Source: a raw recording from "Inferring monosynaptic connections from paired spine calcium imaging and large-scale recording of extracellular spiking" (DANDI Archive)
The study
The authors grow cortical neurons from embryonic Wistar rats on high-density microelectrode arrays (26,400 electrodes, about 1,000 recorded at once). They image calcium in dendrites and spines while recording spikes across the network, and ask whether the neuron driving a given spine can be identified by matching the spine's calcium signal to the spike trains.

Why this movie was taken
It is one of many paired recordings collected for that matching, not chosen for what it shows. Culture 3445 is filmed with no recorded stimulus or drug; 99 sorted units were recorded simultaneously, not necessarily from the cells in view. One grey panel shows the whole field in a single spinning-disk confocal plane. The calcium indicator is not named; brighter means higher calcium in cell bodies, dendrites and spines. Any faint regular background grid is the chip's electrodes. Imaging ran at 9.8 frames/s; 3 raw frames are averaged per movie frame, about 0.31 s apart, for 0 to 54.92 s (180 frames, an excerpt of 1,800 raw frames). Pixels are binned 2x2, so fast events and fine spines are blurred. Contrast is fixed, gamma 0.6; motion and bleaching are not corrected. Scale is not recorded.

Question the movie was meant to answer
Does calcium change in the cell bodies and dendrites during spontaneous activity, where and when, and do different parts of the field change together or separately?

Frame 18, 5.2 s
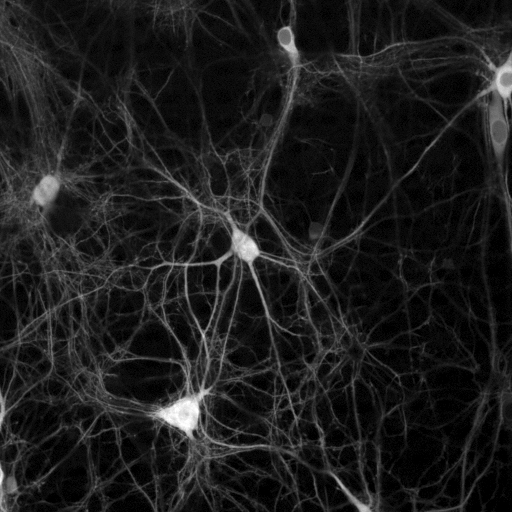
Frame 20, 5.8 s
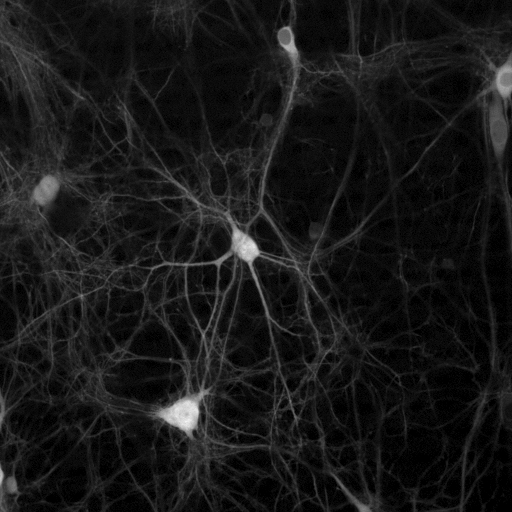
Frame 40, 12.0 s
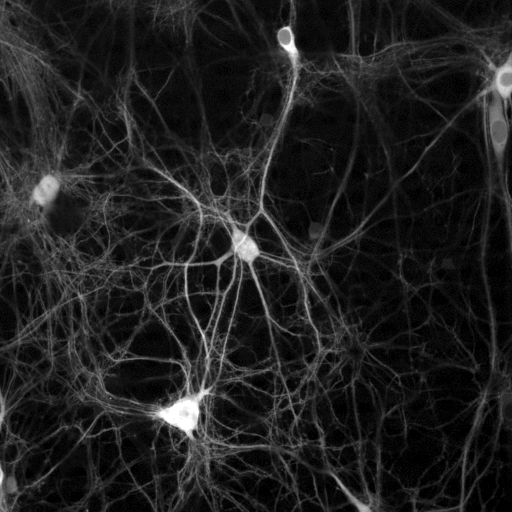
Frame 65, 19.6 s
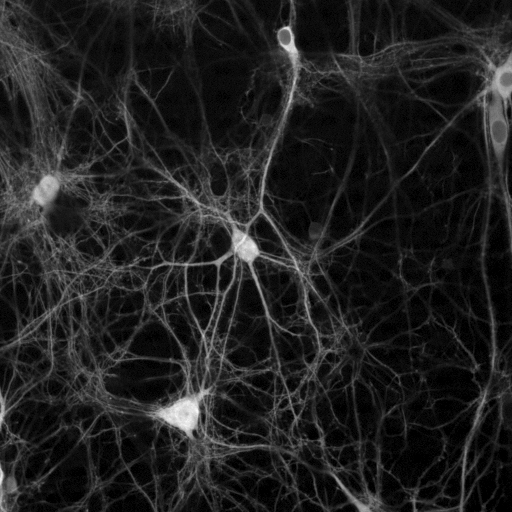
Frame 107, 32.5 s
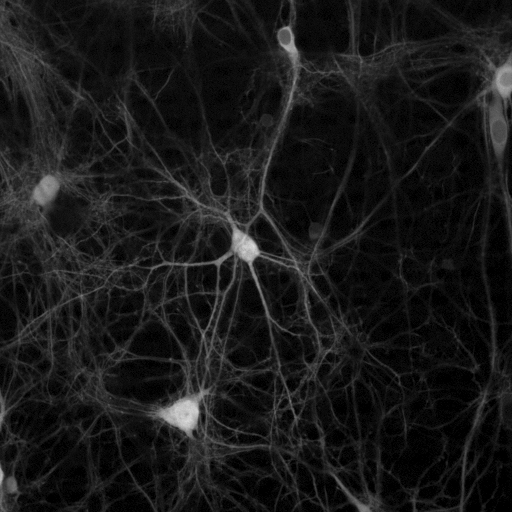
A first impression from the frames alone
Partial bursts are followed by unusually short intervals and then by a fuller burst. The shortest intervals, about 1.5 s, mostly follow bursts that left the upper neuron nearly out: 5.2 to 6.7 s, 18.1 to 19.6 s, 34.7 to 36.2 s and 38.5 to 40 s. The next burst recruits the upper neuron, and at 6.7 and 36.2 s it is among the strongest. The large burst at 6.7 s is followed by a pause of about 3 s. In the kymograph the bands at 5.2 and 34.7 s are thin, with strong bands soon after. Inference: a partial burst may use up only part of a recoverable resource, such as releasable vesicles, or recruit less afterhyperpolarisation, so the network can reignite sooner. Exceptions are 9.8 s (weak, then 1.9 s) and 31.0 s (weak, then 1.8 s), so this is a trend from few events at 0.3 s resolution.

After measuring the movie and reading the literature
Weak bursts arrive late in one culture field
In one filmed field of cultured rat neurons, all six weak bursts are followed by a short wait, but all six also come late after a long wait, and the electrodes show little change in the network's beat, so faster recovery after weak bursts is not established there.

The cultured network bursts about every two seconds. In six of 27 bursts the upper neuron stays nearly dark while others light weakly: 5.2, 9.8, 18.1, 31.0, 34.7 and 38.5 s. The reader saw that four of them are followed by short gaps and then a fuller burst.

The tests this needs most, the full spike trains and a change in release probability, cannot be run here. One test of my own reading came out against it: late arrival of weak bursts did not securely repeat in any of three other movies.

In calcium the short gap is real: shorter than the full-burst median in 6 of 6, including the reader's two exceptions (1.58 against 1.98 s, p=0.001), and the same in four regions. The next burst is above the full-burst median in 5 of 6; 19.6 s fails, and 6.7 and 36.2 s are above average without being among the strongest.

If weak bursts simply let the network recover sooner, spikes should show it. They do so weakly at best: 3 of 6 spike gaps are short, and the medians are both 1.90 s. The mean is 0.17 s shorter, with an interval from -0.38 to +0.01 s, and a looser definition with seven events excludes zero. Meanwhile the calcium gap before each partial burst is longer in 6 of 6, the two flanking gaps together are unchanged (3.82 against 3.78 s), and calcium trails the spike peak more in 6 of 6 than in 90% of full bursts. Simulated frame averaging does not produce that lag. So much of the short gap in this field looks like late arrival. Some true shortening may add to it: size still relates to the next gap after allowing for lag (partial rho 0.50). Lag does not scale with size among full bursts, and one full burst lags 0.30 s. Slow spread from elsewhere is a guess.

The reader's general idea has support elsewhere. In spike lists, smaller bursts precede shorter intervals in four of five other recordings (rho 0.52-0.73); with calcium sizes, in two of three opened movies. A fuller next burst repeats in one of three. Some short gaps there are small bursts just before large ones.

The nearest paper opened, PMC4837393, already links event size to preceding and following quiet times, and PMC3240185 links intervals to depletion and recovery in the same preparation. What is left is late arrival of six weak bursts in one 55 s excerpt. The source paper was not found; the record is silent.

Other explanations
1. Reader's view: a partial burst spends less of a recoverable resource, so the network reignites sooner. About 35%, alone or added to lateness. For: spike relation in 4 of 5 other recordings, residual partial rho 0.50, spike mean -0.17 s with an interval just touching zero. Against: 3 of 6 spike gaps not short; rho -0.02 for spike size; the gap before weak bursts is longer in calcium, reverse of simple recovery from depletion (pre rho -0.55). Vesicles and afterhyperpolarisation cannot be separated.
2. Weak event as an aborted early attempt. About 10%. It fits the 43.7 s array event (20 spikes, no field transient, 1.1 s before the next) and pairs such as 33.4 then 34.2 s in rec_15975312, but the six partial events come late, not early.
3. Artefact of projection, averaging or excerpt. About 5%. Three-frame averaging and 2x2 binning do not make the lag in simulation; drift, saturation and repeats are excluded. The excerpt is 540 of 1,800 raw frames, so chance selection of six events remains possible. The weakest event, 34.66 s (rise 18 units), is nearest the between-event steps (up to 11.5).
4. Regression to the mean for 'next is fuller'. Shuffling does not produce the calcium alternation (p=0.0005), but it is absent in spikes and in 2 of 3 movies.

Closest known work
PMC4837393 (opened, passages), the nearest: cortex slice cultures on arrays. Avalanche size correlates with both preceding and following quiet times; the next avalanche tends to be smaller if close in time, larger otherwise. It cites a larger-burst, longer-following-interval relation in dissociated rat spinal cultures (Streit 2001, not opened). Same: size against following interval and successive sizes. Differs: avalanches, following-interval effect mainly under 400 ms, no calcium imaging, no lag between field and network.
PMC3240185 (opened whole): dissociated rat cortical cultures; the preceding interval best predicts burst length, explained by depletion and recovery. Same preparation; the calcium here has the opposite sign.
PMC3795681 (opened, passages): adaptation gives a seconds-long refractory period in disinhibited cortical cultures; the passages seen do not report the size relation.
PMC1857824 (opened, passages): burst size and duration distributions; nothing seen on following intervals.
PMC5808224, PMC6554329, PMC3240556, PMC4846382: search entries only.
Left as new: only the late arrival of six weak bursts in one field.

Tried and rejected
Lateness in rec_15975315: first looked like a repeat (8 of 8; rho -0.49), withdrawn because most weak events there have near-noise rises and the four measurable ones show no difference (p=0.28). First-active-block onset: noisy at 0.3 s frames and caught unrelated activity at 17.2 s; still post rho 0.49. The first calcium detector missed weak events in 315, replaced by windows locked to the spike list, which in the main movie labels only 34.1, 38.0 and 43.7 s as partial. Dropping the smallest spike events raises the main-movie spike correlation to 0.34, p=0.09. Drift, saturation, repeated frames and size-dependent timing bias were rejected. No drug, calcium change or raw spikes, so mechanism is untested.

